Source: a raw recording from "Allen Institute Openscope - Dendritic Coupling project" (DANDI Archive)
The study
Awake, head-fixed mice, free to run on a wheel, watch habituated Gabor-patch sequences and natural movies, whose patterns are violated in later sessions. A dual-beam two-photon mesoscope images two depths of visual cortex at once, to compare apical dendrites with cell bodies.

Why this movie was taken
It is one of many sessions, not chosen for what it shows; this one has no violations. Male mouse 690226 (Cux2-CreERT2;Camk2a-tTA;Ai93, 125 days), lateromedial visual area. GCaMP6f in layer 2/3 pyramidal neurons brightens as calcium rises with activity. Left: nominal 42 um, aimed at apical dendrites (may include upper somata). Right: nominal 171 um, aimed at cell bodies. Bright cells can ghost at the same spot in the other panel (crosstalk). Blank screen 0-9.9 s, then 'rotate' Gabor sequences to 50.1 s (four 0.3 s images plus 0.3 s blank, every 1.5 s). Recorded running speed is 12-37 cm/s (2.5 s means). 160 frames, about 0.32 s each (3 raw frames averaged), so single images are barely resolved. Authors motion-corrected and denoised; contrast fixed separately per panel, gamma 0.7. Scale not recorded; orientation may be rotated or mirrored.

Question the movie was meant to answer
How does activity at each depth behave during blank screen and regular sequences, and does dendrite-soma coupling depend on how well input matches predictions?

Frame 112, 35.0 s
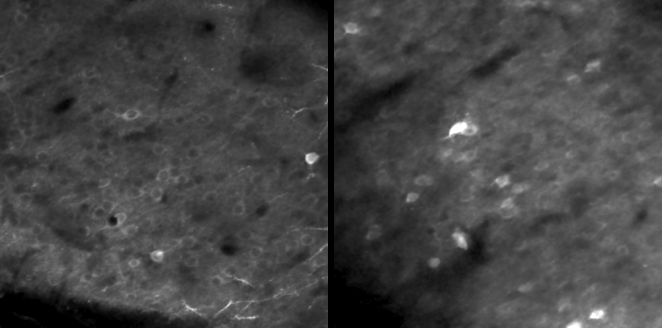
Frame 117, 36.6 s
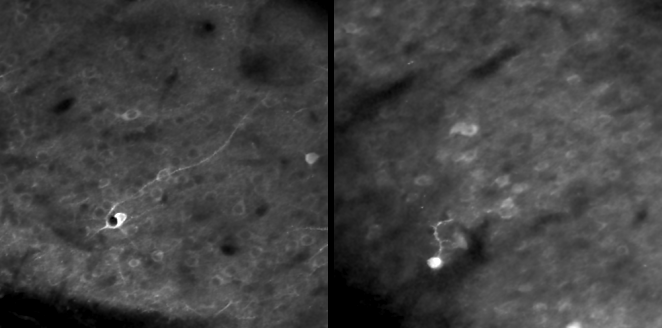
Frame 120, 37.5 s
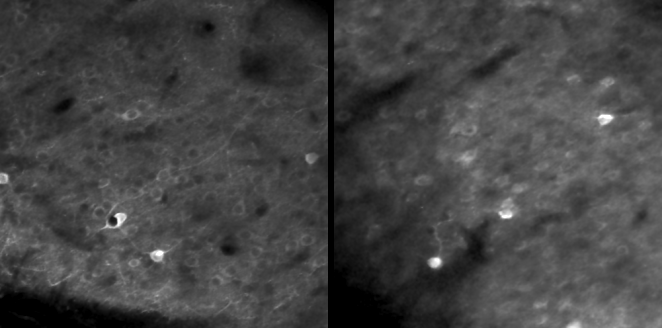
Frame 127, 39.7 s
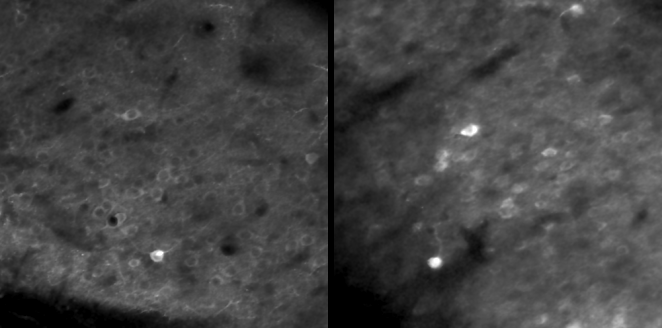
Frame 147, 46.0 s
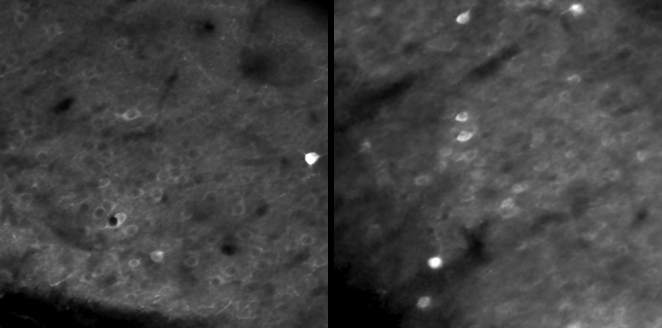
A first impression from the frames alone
A dimming filled cell switches within about 1 s to a bright state that lasts to the end of the movie. Seen: the cell is moderately bright and slowly dimming for 35 s, with no visible process. From 35.3-36.6 s it saturates while a thin, kinked, partly beaded process appears. The soma is saturated in every later sheet frame, about 14 s, whereas most other deep bursts fade in 1-3 s. The process weakens first but stays faintly traceable and re-brightens near 43.8-44.1 s. Known: GCaMP6f decays far faster than this, so calcium must be repeatedly or continuously resupplied. Inference: this is a state change (tonic firing, a plateau-like state or failing calcium handling) and not one burst. The round filled body and tortuous process also leave open an unhealthy cell or an atypical cell type. No comparably bright cell appears at the matching shallow spot, so crosstalk is unlikely. The notes record the onset and renewed firing but do not treat the sustained state as a finding.

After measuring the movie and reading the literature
One filled neuron's body stays bright after bursts
One unusually bright, indicator-filled neuron jumped in calcium signal within about a second and its cell body stayed raised for the last 14 s of the movie, under repeated bursts, while its branch fell back most of the way; the cause is untested.

What cannot be tested comes first: there are no spikes, no undenoised or full-session traces, no z-stack, and the cell was not found on other days. A control comparing soma and dendrite in an ordinary neuron failed. The cause is therefore open.

The event itself is real, in one cell. A round, filled neuron beside a vessel shadow dims for 35 s, then more than doubles in raw brightness between 34.7 and 36.6 s and stays raised to the end. Its surroundings do not brighten, the tissue shifts by at most 0.25 px and the matching shallow spot barely changes. Among 58 active deep cells in this movie it has the longest bright run, 14.5 s against a median of 1.3 s; 1 of 24 shallow cells reached 12.0 s.

It is not a flat plateau. Five peaks ride on a raised floor, and the late solid white is the display ceiling. Six of six earlier small transients left little behind, while both large bursts left a third to a half of their size. The falling baseline exaggerates this contrast somewhat, and one later event disagrees between soma core and edge.

Soma and process part company. They rise together at this 0.32 s resolution, but 1.6 s after the peak the process is at 10-19% of its burst and the soma annulus at 61%. The proximal process does stay slightly raised, which favours continued firing, and weak firing could be lost in the process or to denoising.

One of five other movies shows the same combination: a filled cell in a later session of this mouse, bright for 29.6 s with processes flashing in bursts, then falling with a time constant of 2.7 s. That argues against slow clearance alone. Two more movies contain shorter long runs (5.7-8.2 s) whose processes I did not examine; two show none, one of them uninformative. Across 181 deep cells the four brightest at rest are the four longest-lasting, but I chose that contrast afterwards, the overall correlation is nil, and the fifth-brightest lasted only 0.95 s.

My reading, inferred, is a heavily labelled and perhaps unhealthy neuron that bursts repeatedly and clears somatic calcium slowly after large loads (about 50%). Persistent firing in an otherwise ordinary cell is close behind (about 38%). The nearest paper I opened describes nucleus-filled GCaMP neurons with abnormal, overlong signals; burst-triggered plateaus are known in slices. What is left is the single-cell time course, in two cells of one mouse. The record does not report it. A practical inference is that such a cell could mimic dendrite-soma uncoupling and deserves flagging before coupling is measured.

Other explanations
1. Continued (tonic) firing or a plateau-like persistent state in an otherwise ordinary neuron, ~38%. For: rapid onset, 5 peaks after the step, the proximal process floor stays 94-197 units up, and the sister cell's tau of 2.7 s when it goes off. Against: the mid-process floor is near its earlier level at 3 of 4 later windows while the soma edge is raised in 4 of 4. Small soma events also give weak process signals, so low-rate firing in the process could be missed.
2. Pure slow linear filter with a fixed time constant, ~8%. For: driven by the process trace it gives R2 0.94-0.96 for tau 20-100 s, and the early decline fits tau 14-35 s. Against: 6 of 6 pre-step transients leave little pedestal and 2 of 2 large bursts leave a big one, although baseline slope and indicator non-linearity weaken this; tau is also unconstrained above ~20 s.
3. Depth or motion shift, <=2%. 
4. Crosstalk, <=2%: the matching shallow spot changes by ~100 units (2322 to ~2422) against >3500 in the deep core. 
5. Display clipping: explains the late flatness, not the step. 
6. Running speed rises from 16 (35-37.5 s) to 28 cm/s (37.5-40 s): n=1 coincidence in time, untestable here.

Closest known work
Nearest that I opened: PMC9699699 (passages). Chronic or high GCaMP fills nuclei, nucleus-filled neurons in vivo respond abnormally, and cultured neurons show calcium events up to ~10-fold wider. Same: filled cells, overlong signals. Differs: GCaMP6m, virus or culture, no single-cell step, and no soma-process split in the passages I read. 
PMC11630621 (opened, passages): prefrontal layer 2/3 pyramidal cells in slices show burst-triggered plateaus and firing for seconds under muscarine, independent of the apical dendrite. Same: a burst triggers a sustained somatic state. Differs: slice, drug, electrophysiology. 
PMC5604087 (opened, passages): epileptiform events in GCaMP6 mice, including Cux2;Camk2a-tTA;Ai93 (1/7). Differs: brief and widespread. 
PMC11232372 and PMC5904127: seen as search abstracts only, on calcium-loaded GCaMP-filled cells in injured slices, and GCaMP perturbing L-type channels with nuclear accumulation. 
PMC3777791 and PMC2858873 were not available and are not used. 
Left as new: only the time course in single cells in awake visual cortex (2 cells), with a soma that stays up while its process falls.

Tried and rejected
Process leading the soma: visible faintly at frames 111-114, but in step once scaled. Same cell across sessions: fields registered, no filled cell at the predicted place. Nucleus versus cytosol by radial profile: inconclusive; at 4-5 px the slow decline is 0.52, the events 0.63-1.27, the step 0.70. Leaky-integrator time constant: unconstrained. Ordinary soma-dendrite control: failed, mask contaminated by another source, so it is untested whether the split is peculiar to filled cells. Fill versus duration over all cells: none (rho 0.08). 
Could processing have made it? The data are one optical plane, denoised by the authors, averaged in threes, clipped and shown as a 50 s excerpt. Averaging and denoising would blur fast events and could hide a weak process signal or a sub-0.3 s lead, but are unlikely to make a 14 s step confined to one cell. Clipping made it look flatter than it is. The excerpt hides when the state ends and how often it occurs.

